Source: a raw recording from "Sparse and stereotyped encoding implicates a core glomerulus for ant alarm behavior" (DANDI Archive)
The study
The authors image odour-evoked calcium signals in the antennal lobe, the first smell centre of the brain, in living clonal raider ants (Ooceraea biroi). They ask how alarm pheromones are represented across glomeruli and how alike this is between individuals.

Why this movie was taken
It is one of many recordings, each with one odour (alarm pheromone, general odorant or paraffin oil control). This one belongs to the general odorant set: 48% ethanol, given from 2.3 to 7.3 s, to a 55-day-old worker. Olfactory sensory neurons express GCaMP6s (ObirOrco-QF2, 15xQUAS-GCaMP6s), brighter when calcium rises; the line also carries ie1-DsRed. Right antennal lobe; up is lateral, right anterior, though the picture may be rotated or mirrored. Left panel: fluorescence, dim planes brightened. Right panel: rise over the first two volumes, black 0% or less to white +150%; falls are not shown, and movement or depth drift can cause speckle, patches or bright edges. Two-photon maximum projection of 8 of 33 planes, 35-140 µm deep, so depths overlap. 40 volumes, about 1.2 s apart, 0 to 47.18 s; 0.385 µm per pixel. Sideways shifts were corrected; bleaching was not. No clock or scale bar is printed.

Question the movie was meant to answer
Does fluorescence in the antennal lobe change around the ethanol pulse, and if so where, when and for how long?

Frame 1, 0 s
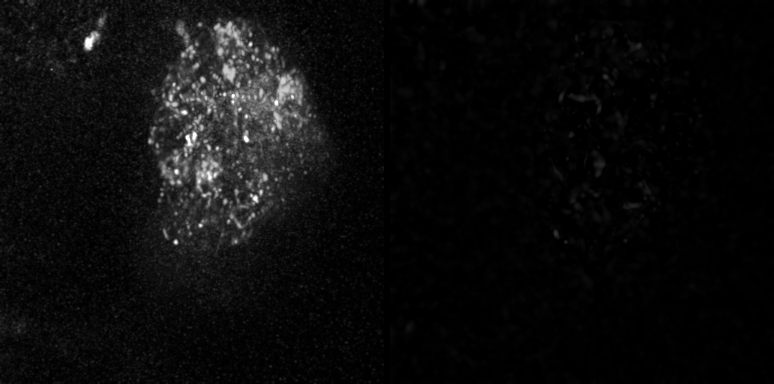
The antennal lobe is resting before the odour arrives, and the olfactory sensory neurons' axon terminals fill it with baseline GCaMP6s signal. Their cell bodies sit in the antenna, where odorant receptors paired with Orco form cation channels. Odour binding depolarises the neuron, spikes travel down the antennal nerve, and calcium enters the terminals to trigger transmitter release onto projection neurons and local interneurons. In other insects, neurons sharing a receptor generally converge on one glomerulus, so an odour becomes a spatial pattern of active glomeruli; clonal raider ants have about 500. Only the sensory input is labelled here, so a brightening would report calcium in those axons, not the output of the lobe.

The terminals form a compact oval of patchy neuropil studded with bright puncta, probably varicosities or axon bundles with more indicator or higher resting calcium. Brightness at rest therefore does not identify active glomeruli, and stacked depths blur their borders. The change map is nearly blank, with thin scattered flecks that look like noise or slight movement, although this volume is itself part of the baseline. Ethanol at 2.3 s will test whether a general odorant recruits a few glomeruli, many, or none, and how long their calcium stays raised.

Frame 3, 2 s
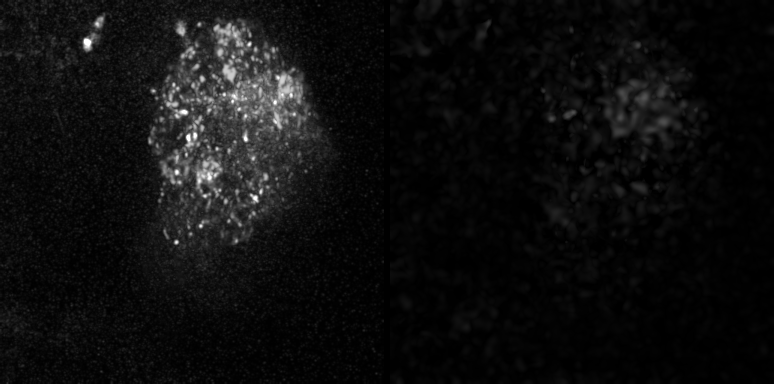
The sensory axon terminals give no secure ethanol response yet, although one sector looks raised within about 1.3 s of valve opening. A faint, coherent patch, nominally anterolateral, averages about 26% above baseline at its centre against about 8% across the rest of the lobe. Bright and dim terminals within it rise alike, so it does not simply follow resting brightness.

Ethanol could be opening receptor-Orco channels, so that spikes admit calcium at these terminals. The timing makes that doubtful, because vapour must first travel to the antenna. In the same lab's recordings, the first five volumes serve as baseline, before calcium responses are typically detected (PMC11265976), and in this ant a far stronger odour, 3-hexanone, produced a steep rise only about 2.5 s after valve opening.

A small shift in depth between this volume and the two baseline volumes is therefore at least as likely. A second ethanol trial on this ant showed no such patch at this time. Fine speckle also covers the field, partly because this volume no longer contributes to its own baseline.

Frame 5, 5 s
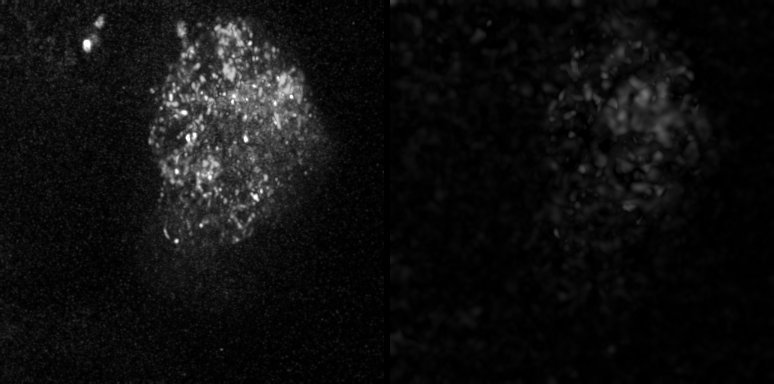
The sensory axons may now be starting to answer the ethanol, but the clearest candidate is not the broad anterolateral glow. That sector stays raised in the same place, dipping slightly at 4 s and then broadening, at roughly 20% on average. Because it appeared almost with valve opening, it could be a fixed depth offset from the baseline volumes as easily as a calcium plateau.

Two small groups of terminals in the posterolateral lobe, one at the rim and one just inside it, have risen from a few percent to about 20 to 30% in a single volume. A delay of roughly two and a half seconds suits vapour reaching the antenna, receptor-Orco channels opening and spikes bringing calcium into the terminals. One volume cannot establish this.

Other flecks toward the medial side and rim are scattered among bright puncta, and the bright body outside the lobe has changed, so slight movement in depth probably explains many of them. Ethanol seems at most to engage a limited set of glomeruli at these depths.

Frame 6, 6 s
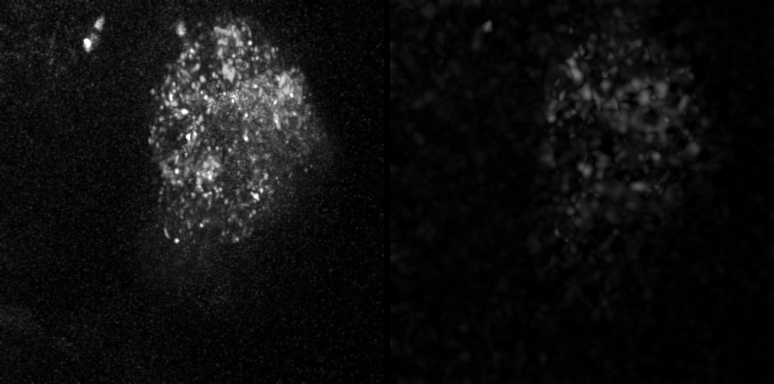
Two groups of posterolateral sensory terminals are probably taking up calcium in response to ethanol. The patch at the rim and the spot just inside it have both climbed to about 40% above baseline, roughly doubling in one volume. In a second ethanol trial on this ant, terminals at nearly the same two places rose over the same seconds, so this is more than random displacement. Receptor-Orco current in the antenna would drive the spikes that open calcium channels in these axons.

The anterolateral sector behaves differently. Its mean is almost unchanged, but the broad glow has broken into lumps with darker gaps. Adaptation is a poor explanation: in Drosophila, calcium in these terminals stays raised during a steady odour even while antennal firing adapts (PMC6581506), and GCaMP6s releases calcium slowly.

Tissue movement probably breaks up the glow and adds the many flecks across the middle of the lobe, since the bright body outside it also appears in the change map. Movement may inflate the posterolateral rise too, but need not account for all of it.

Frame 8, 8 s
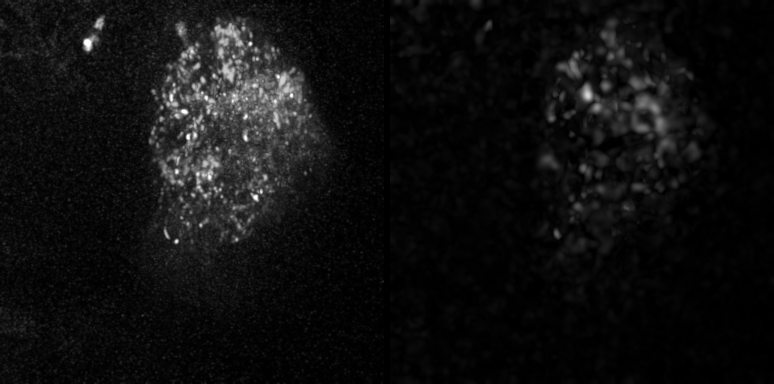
Several separate groups of sensory terminals now carry raised calcium, about a second after the valve closed. The posterolateral rim patch has held near 40 to 50% for three volumes, and the spot just inside it has jumped to about 85%, the strongest signal in the map. In the anterolateral sector, terminals at the medial edge of a ring around a dark core have risen from about 20 to 50%.

In a second ethanol trial on this ant, terminals at nearly the same three places brightened over these seconds, so an odour-evoked response is probable. Valve closure does not end it at once: vapour that takes a couple of seconds to reach the antenna should also leave late, and GCaMP6s releases calcium slowly. An off-response is possible but not shown.

The resting pattern of puncta departs further from baseline here than in any volume so far, so movement in depth probably adds to the exact heights and to the lumps elsewhere. The ring could be terminals around one glomerulus, though overlapping depths could also make it.

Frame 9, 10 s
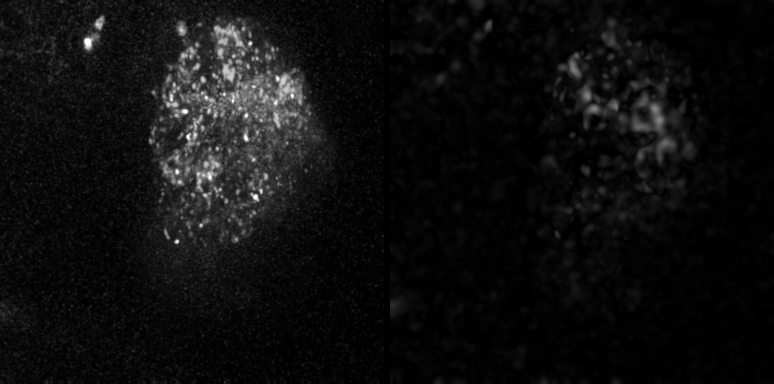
Posterolateral and anterolateral sensory terminals are still holding calcium more than two seconds after the valve closed, while scattered signal in the medial half of the lobe has faded. The rim patch remains near 47% and the medial edge of the anterolateral ring near 55%. The posterolateral spot just inside the rim has fallen by almost half, so neighbouring groups need not clear together.

This separation fits a local response on top of movement, because displacement affecting the whole lobe would be expected to change the medial flecks and these groups together. Lingering ethanol, continued firing or slow calcium clearance could sustain the signal. In Drosophila, too, many olfactory axon responses outlast the odour (PMC5960692).

A crescent just medial to the ring has begun to show, at less than 30%. The dark core of the ring shows only that those terminals did not rise, since falls are hidden, so the ring need not outline one glomerulus. Shifting varicosities may still shape its sharper edges.

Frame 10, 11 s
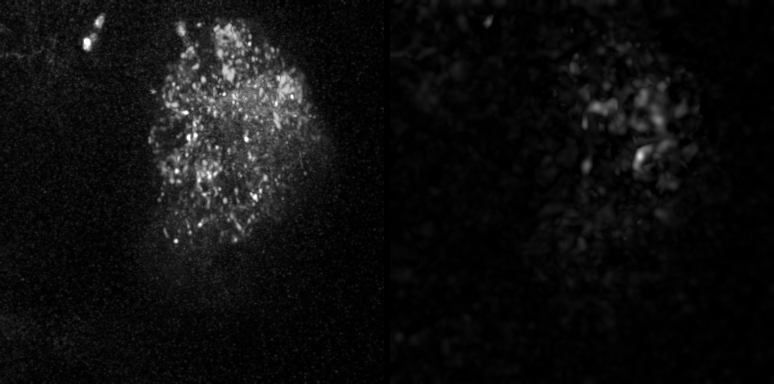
A further group of sensory terminals has probably joined the ethanol response, more than three seconds after the valve closed. The crescent just medial to the anterolateral ring jumps from about 28 to 76% in one volume and is now the brightest feature in the map. In a second ethanol trial on this ant, a central site within about 4 micrometres of it rose almost as abruptly, one volume earlier. Terminals with a higher threshold or slower receptors could respond late to lingering vapour. So fast a rise may still include varicosities moving into these planes.

The medial edge of the anterolateral ring holds near 50%, while the rest of the ring has softened slightly. Posterolaterally, the rim patch and the spot inside it have both dropped to about 20 to 25%, as terminals would when firing subsides and pumps extrude calcium, although the halving within one volume is abrupt enough that movement probably contributes. A patch closer to the centre has widened, and its link to ethanol is less clear.

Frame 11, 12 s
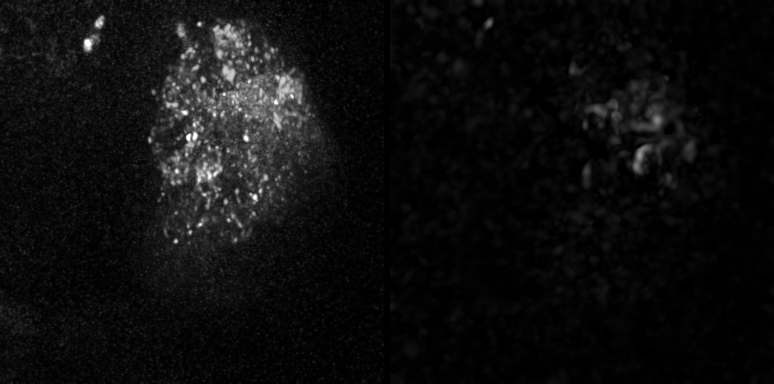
The medial edge of the anterolateral ring and the crescent beside it keep their calcium nearly five seconds after the valve closed, while the haze around them fades. The ring's bright spot stays near 50% and the crescent remains above 50%, but the lateral arc weakens and the lobe-wide rise drops by about a quarter.

The resting pattern of puncta is closer to its baseline arrangement now than at any time since the pulse ended. Tissue returning toward its starting depth would remove displacement signal from the change map, so what survives is the better evidence for calcium. Fading haze therefore need not mean that terminals are clearing calcium, and two sites seem to be holding it.

The posterolateral rim patch has fallen to about 18% and the spot just inside it is back near baseline. Falling spike rates with calcium pumped out would do this, helped by the change in depth. The nearby patch has thinned around a dark gap and still has no secure cause.

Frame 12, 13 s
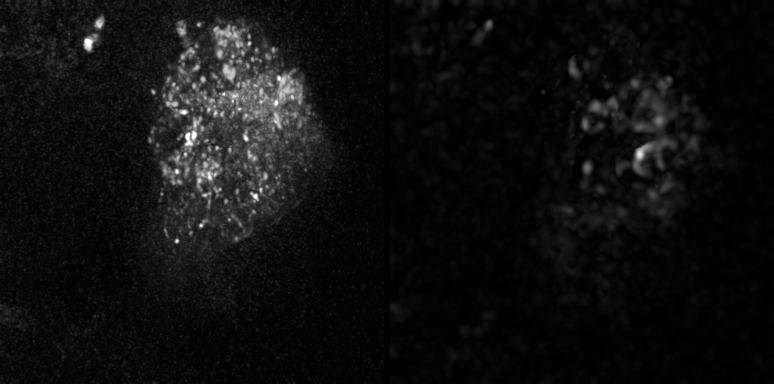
The crescent and the anterolateral ring are still raised six seconds after the valve closed, so calcium at these sites has not yet cleared. The crescent brightens again to about 80% and extends into an arch, while the ring's medial spot holds near 50% as broader haze returns around the dark core. Lingering vapour or continued firing could keep these terminals loaded.

The tissue has also shifted in depth again: a pair of bright varicosities in the posterior lobe now looks fused, a central one has dimmed, and the dim anterior margin is more visible. The returning haze, the arch and a faint medial glow rise together with that shift, so they probably owe much to displacement.

Posterolaterally, the rim patch recovers part of its signal, to about 30%, and the patch nearer the centre becomes ring-like. Terminals around glomerular borders could make such rings, but so could displaced structures. The steady ring spot is the firmer sign of residual calcium, and the new outlines do not establish newly recruited glomeruli.

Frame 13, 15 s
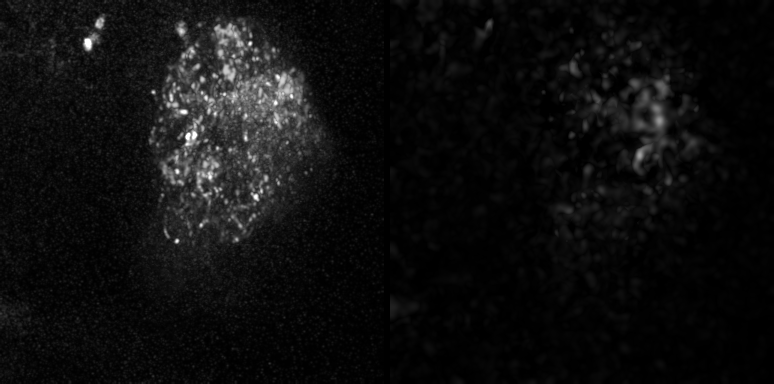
The medial spot of the anterolateral ring remains raised about seven seconds after the valve closed, at roughly 60%, its highest level so far. The ring around the dark core is still in place, and a second bright spot adjoins it. Residual calcium, kept up by lingering odour or continued spiking, could explain the persistence. In a second ethanol trial on this ant, terminals at nearly the same place were also still strongly raised at this time.

The crescent just medial has dimmed from about 80 to 55% and lost most of its arch, and the posterolateral ring has broken into small flecks. The rim patch beyond it holds near 30%. The puncta have not returned toward their baseline arrangement; they have moved a little farther from it, and the bright posterior pair still looks merged. Loss of the arch could therefore be falling calcium, further displacement or both. The crescent itself, now present for several volumes, probably includes some calcium signal.

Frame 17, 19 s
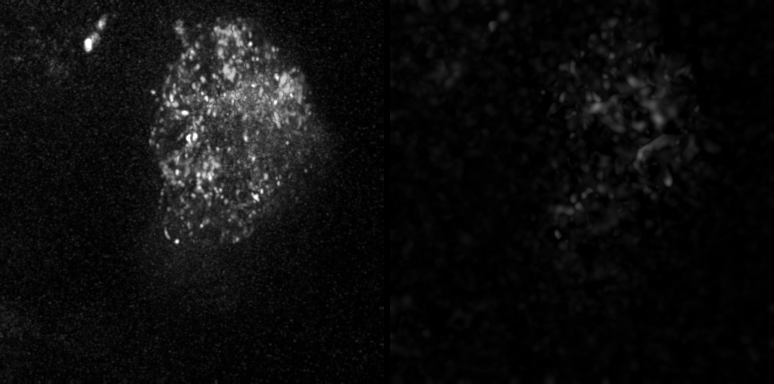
The ethanol-linked terminals are probably now clearing calcium, some twelve seconds after the valve closed. The ring's medial spot stays near 50% until 17 to 18 s, then slips below 40% by 19 s as the ring breaks into an oblique chain of lumps. The posterolateral rim patch has also faded, from nearly 30% at 15 s to about 17%. Falling spike rates, with calcium pumped out of the axons, would produce both. In mouse sensory neurons GCaMP6s signals decay with a time constant of about 0.7 s (PMC5898788), so lingering odour or prolonged firing probably delayed the fall; bleaching may add a little.

The crescent just medial does not fade in step. It weakens, rebrightens at 18 s, then flattens into a thin arch reaching anteriorly. Such edge-like changes suggest that varicosities moving in depth modulate whatever calcium signal remains there. A faint medial band comes and goes within about a volume, and a small patch posterior to the fading ring brightens, so neither counts as a response yet.

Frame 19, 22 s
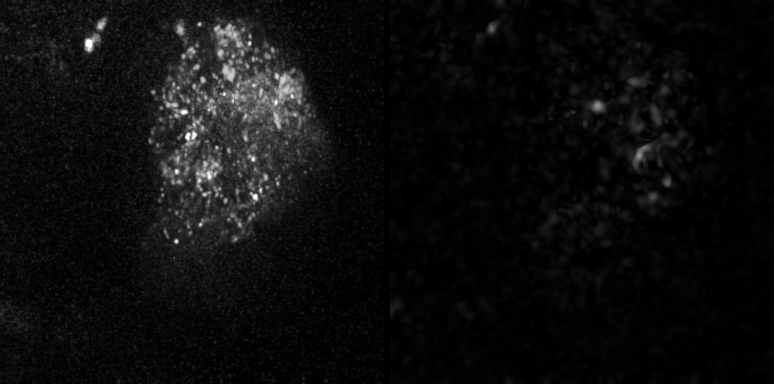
Calcium at the ethanol-linked terminals is still falling about fifteen seconds after the valve closed, which supports slow clearance. The posterolateral rim patch is now down to a few percent. The oblique anterolateral chain has shrunk to one main bright spot, itself down to about 20% by 22 s, with only faint curved streaks around the dark core. Spiking has probably fallen toward its resting rate there, leaving pumps and exchangers to remove what remains. The puncta now lie nearer their baseline arrangement than at 19 s, so less displacement signal also contributes to the loss.

The small patch posterior to this sector has instead persisted and condensed into a round, brighter spot. Late or spontaneous calcium entry could produce it, but its timing gives no clear link to ethanol. The medial crescent has lost its anterior arm while its posterior end hooks and brightens. With edge signal at the body outside the lobe, movement in depth is the likelier cause of that reshaping. A dim patch medial to the crescent appears only in this volume, so it does not yet count.

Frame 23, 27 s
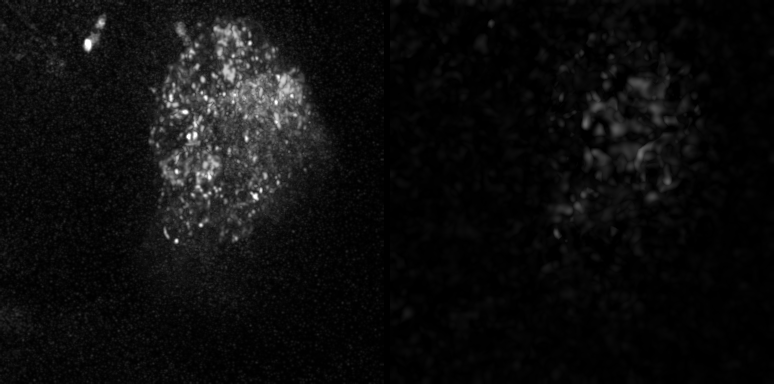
The anterolateral sector refills with haze some sixteen to twenty seconds after the valve closed, but the terminals most clearly linked to ethanol do not recover with it. The ring's medial spot rebounds briefly at 23 s and settles near 25%, and the posterolateral rim patch stays within a few percent of baseline. Slow calcium clearance at those sites therefore still fits. The haze thickens from faint streaks into broad patches at 27 s, although the sector's mean rises only from about 9 to 13%.

With no new odour given, renewed spiking would have to be spontaneous or driven by residual vapour. Depth movement is a likelier cause of the haze: new lumps and curved edges also appear at 27 s across the central lobe, where no ethanol response was established, and the resting pattern of puncta has moved away from baseline again. The medial crescent faded by 24 s and returned within a volume, more like varicosities leaving and re-entering these planes than calcium cycling.

The round posterior spot faded by 24 s, so it was transient; a brief spontaneous calcium rise remains possible. A posteromedial haze grew by 25 s and changed little by 27 s.

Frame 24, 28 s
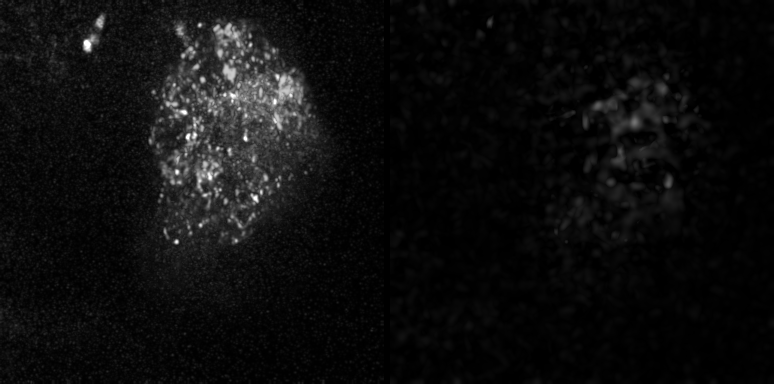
The anterolateral sensory terminals remain modestly above baseline about twenty-one seconds after ethanol stopped, but their signal has been rearranged rather than smoothly lost. The broad patches of 27 s have become smaller lumps around one brighter spot, with new dark gaps medial to it. Emptying terminals of calcium should dim one fixed pattern over several seconds; this pattern was redrawn within a single volume.

The medial crescent's arch has gone, leaving a short spot near its anterior end beside an unraised, lens-shaped gap. Across the rest of the lobe, puncta have sharpened or changed shape, including the bright posterior pair and a curved structure at the posteromedial rim, which is now reduced to dots. The tissue has probably moved in depth again, which strengthens the view that much of the 27 s rebound was displacement rather than renewed spiking. Some residual calcium may persist beneath it, but this interval cannot separate the two.

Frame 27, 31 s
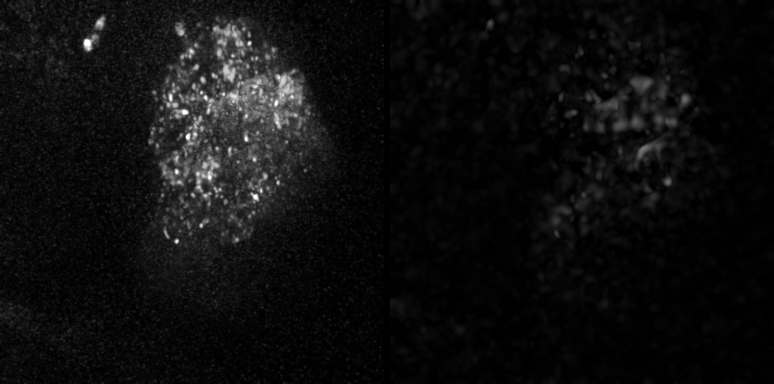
The anterolateral sensory terminals stay modestly above baseline about twenty-four seconds after the valve closed, with neither clear calcium clearance nor a convincing new rise. The sector's overall elevation holds at about 15 to 16%, but its interior is redrawn from volume to volume: a lumpy band with a hook, then separate patches, and now a row of lumps with a patch lateral to it. Residual calcium could underlie the steady part, but an offset from depth drift would look much the same.

The medial crescent returned at 29 s, thinned and dimmed at 30 s, and is a sharp arch again at 31 s. Such quick changes of outline are hard to reconcile with slow GCaMP6s, so varicosities are probably moving in and out of these planes. Body movements or haemolymph pumping could rock the brain this way, though neither is visible here. The small spot anteromedial to the crescent persists throughout, while a weak posteromedial patch has re-formed; neither can be tied to ethanol.

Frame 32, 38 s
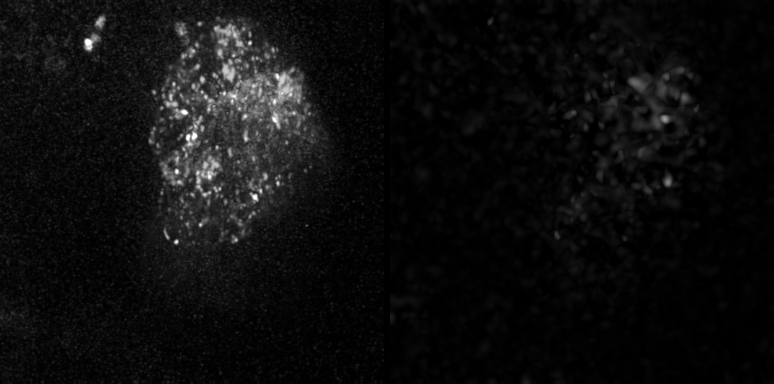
The anterolateral sensory terminals are only modestly above baseline some thirty seconds after the valve closed, at about the same average as at 31 s. Their course was not smooth calcium clearance: the sector brightened at 33 s, together with scattered flecks elsewhere in the lobe, dropped from about 20 to 12% within one volume, and has since fluctuated between 12 and 17%. A rise shared across the lobe and lost that fast suggests tissue displacement more than renewed spiking. A steady offset in depth would also explain why the average shows no decline.

A compact spot at the sector's medial edge appeared at 34 s and has persisted beside a dark core, close to where the ring's medial spot lay. A local group of axons could be holding raised calcium there, but its sharp border better fits a displaced varicosity. The small spot anteromedial to the crescent also persists, probably for a similar reason, while the crescent has dwindled to a trace. The posteromedial patch stood out around 34 to 35 s and faded, so it was transient and has no clear tie to ethanol.

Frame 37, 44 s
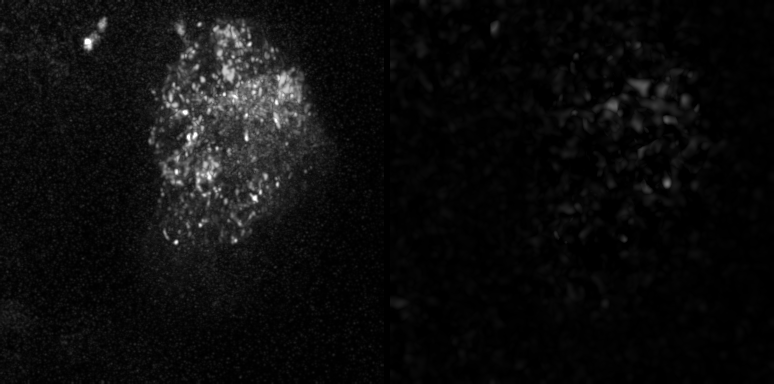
The anterolateral sensory terminals show no renewed ethanol response and no clean return to baseline some thirty-six seconds after the valve closed. A weak haze spread medially and posteriorly through the sector at 40 to 41 s, then broke into small lumps by 44 s as the sector's mean slipped from about 15 to 11%. Its lumps changed shape from volume to volume, so small movements in depth explain it at least as well as a brief spontaneous rise in calcium.

One lump at the sector's lateral side stays in place throughout. Such steadiness could mean lasting calcium in a few axons, but a fixed depth offset from the baseline volumes would look the same. The compact spot at the medial edge has faded to a dim bar, while the small spot anteromedial to the crescent persists and the crescent remains a thin streak. A patch of haze medial to the crescent at 39 s lasted about one volume, too brief to count as recruitment. Any residual ethanol-linked calcium is now inseparable from drift.

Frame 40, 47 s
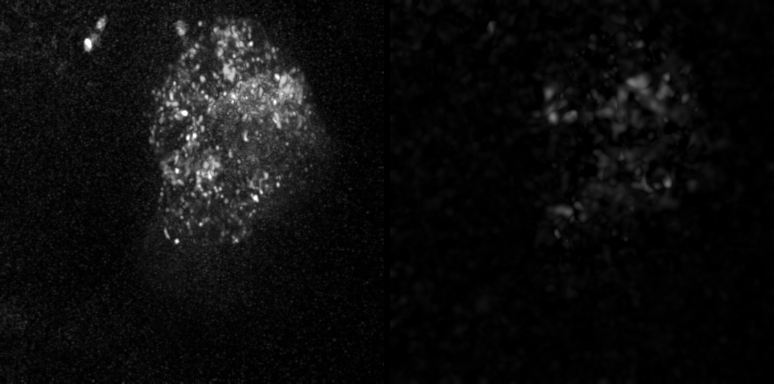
The sensory terminals rise again in several separate parts of the lobe about forty seconds after the valve closed, so this is probably not a delayed odour response. The anterolateral sector thickens from lumps into joined patches over three volumes, from about 10 to 16%, while a posterolateral cluster appears at 46 s and persists, a posteromedial patch builds from 45 s, and weak haze fills the central lobe. Spontaneous spiking could admit calcium at these sites. Tissue movement is more likely, because the resting pattern of puncta drifts farther from baseline with each of these volumes, a sharp central varicosity changes and the bright posterior pair alters shape. The small spot anteromedial to the crescent stays fixed, as a lasting depth offset would.

The posterolateral cluster lies medial to the rim patch that rose during the pulse, and that patch stays near baseline, so the ethanol-linked terminals there are not being reactivated. The broad anterolateral haze, by contrast, is now about as strong as it was at 2 to 4 s, which weakens it as evidence of an odour response. Timing, and agreement with a second trial, are safer guides than coherence or fixed position; a paraffin oil control is still needed.

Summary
Olfactory sensory neurons detect odour in the antenna through receptor-Orco channels, then fire along axons into the antennal lobe. There, calcium entering their terminals triggers transmitter release and brightens GCaMP6s. At 0 s the terminals showed a patchy resting signal. A broad anterolateral haze appeared within about 1.3 s of valve opening, too early for a secure odour response. From about 5 s, two posterolateral groups of terminals rose, reaching roughly 50 and 85% at 8 s. The medial spot of an anterolateral ring followed at 8 s, holding near 50% until 17 to 18 s, and a medial crescent rose at 11 s. The posterolateral rim patch was near baseline by 21 s, and the ring spot had fallen to about 20% by 22 s. Haze and lumps then came and went across the lobe, with a rise at several sites at 46 to 47 s. Puncta changing shape show that tissue moved in depth, so the later signal cannot be read as calcium alone.

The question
Fluorescence probably does change around the pulse, in a few small groups of terminals rather than one broad sector. They rise two and a half to nine seconds after valve opening, in the posterolateral lobe, the anterolateral ring and the medial crescent. A second ethanol trial on the same ant brightened nearly the same places at similar times, which random movement would not do; a stereotyped movement evoked by the odour is not excluded. Duration varies: the inner posterolateral spot is back near baseline by 12 s, the rim patch by 21 s, and the ring spot declines after 18 s. The crescent's end cannot be read. The anterolateral haze is not good evidence: that second trial lacked it at 2 to 6 s, and it returned to similar strength at 33 and 47 s with no new odour. Individual glomeruli cannot be assigned, and no paraffin oil control was seen.

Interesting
First, the response sites came on in sequence, the rim at 5 to 6 s, the ring spot at 8 s and the crescent at 11 s. Receptors with different sensitivity, or different delays in vapour reaching them, could cause this. Confidence is low to moderate; a photoionisation detector, antennal recordings and several concentrations would test it.

Second, the ring spot outlasted ethanol by about ten seconds, longer than GCaMP6s decay should require. Vapour may linger, or neurons may keep firing. In Drosophila, many olfactory axon responses also outlast the odour (PMC5960692). Confidence is moderate; varied pulse lengths would separate these.

Third, separate sites rose together at 46 to 47 s, and the medial crescent waxed and waned around 23 to 31 s. Spontaneous firing could explain the late rise, while body movement or haemolymph pumping could shift varicosities in depth. Movement is likelier for both, because the puncta changed with them. Faster volumes, a calcium-insensitive reference in the same axons, simultaneous body video and odour-free trials would tell them apart.

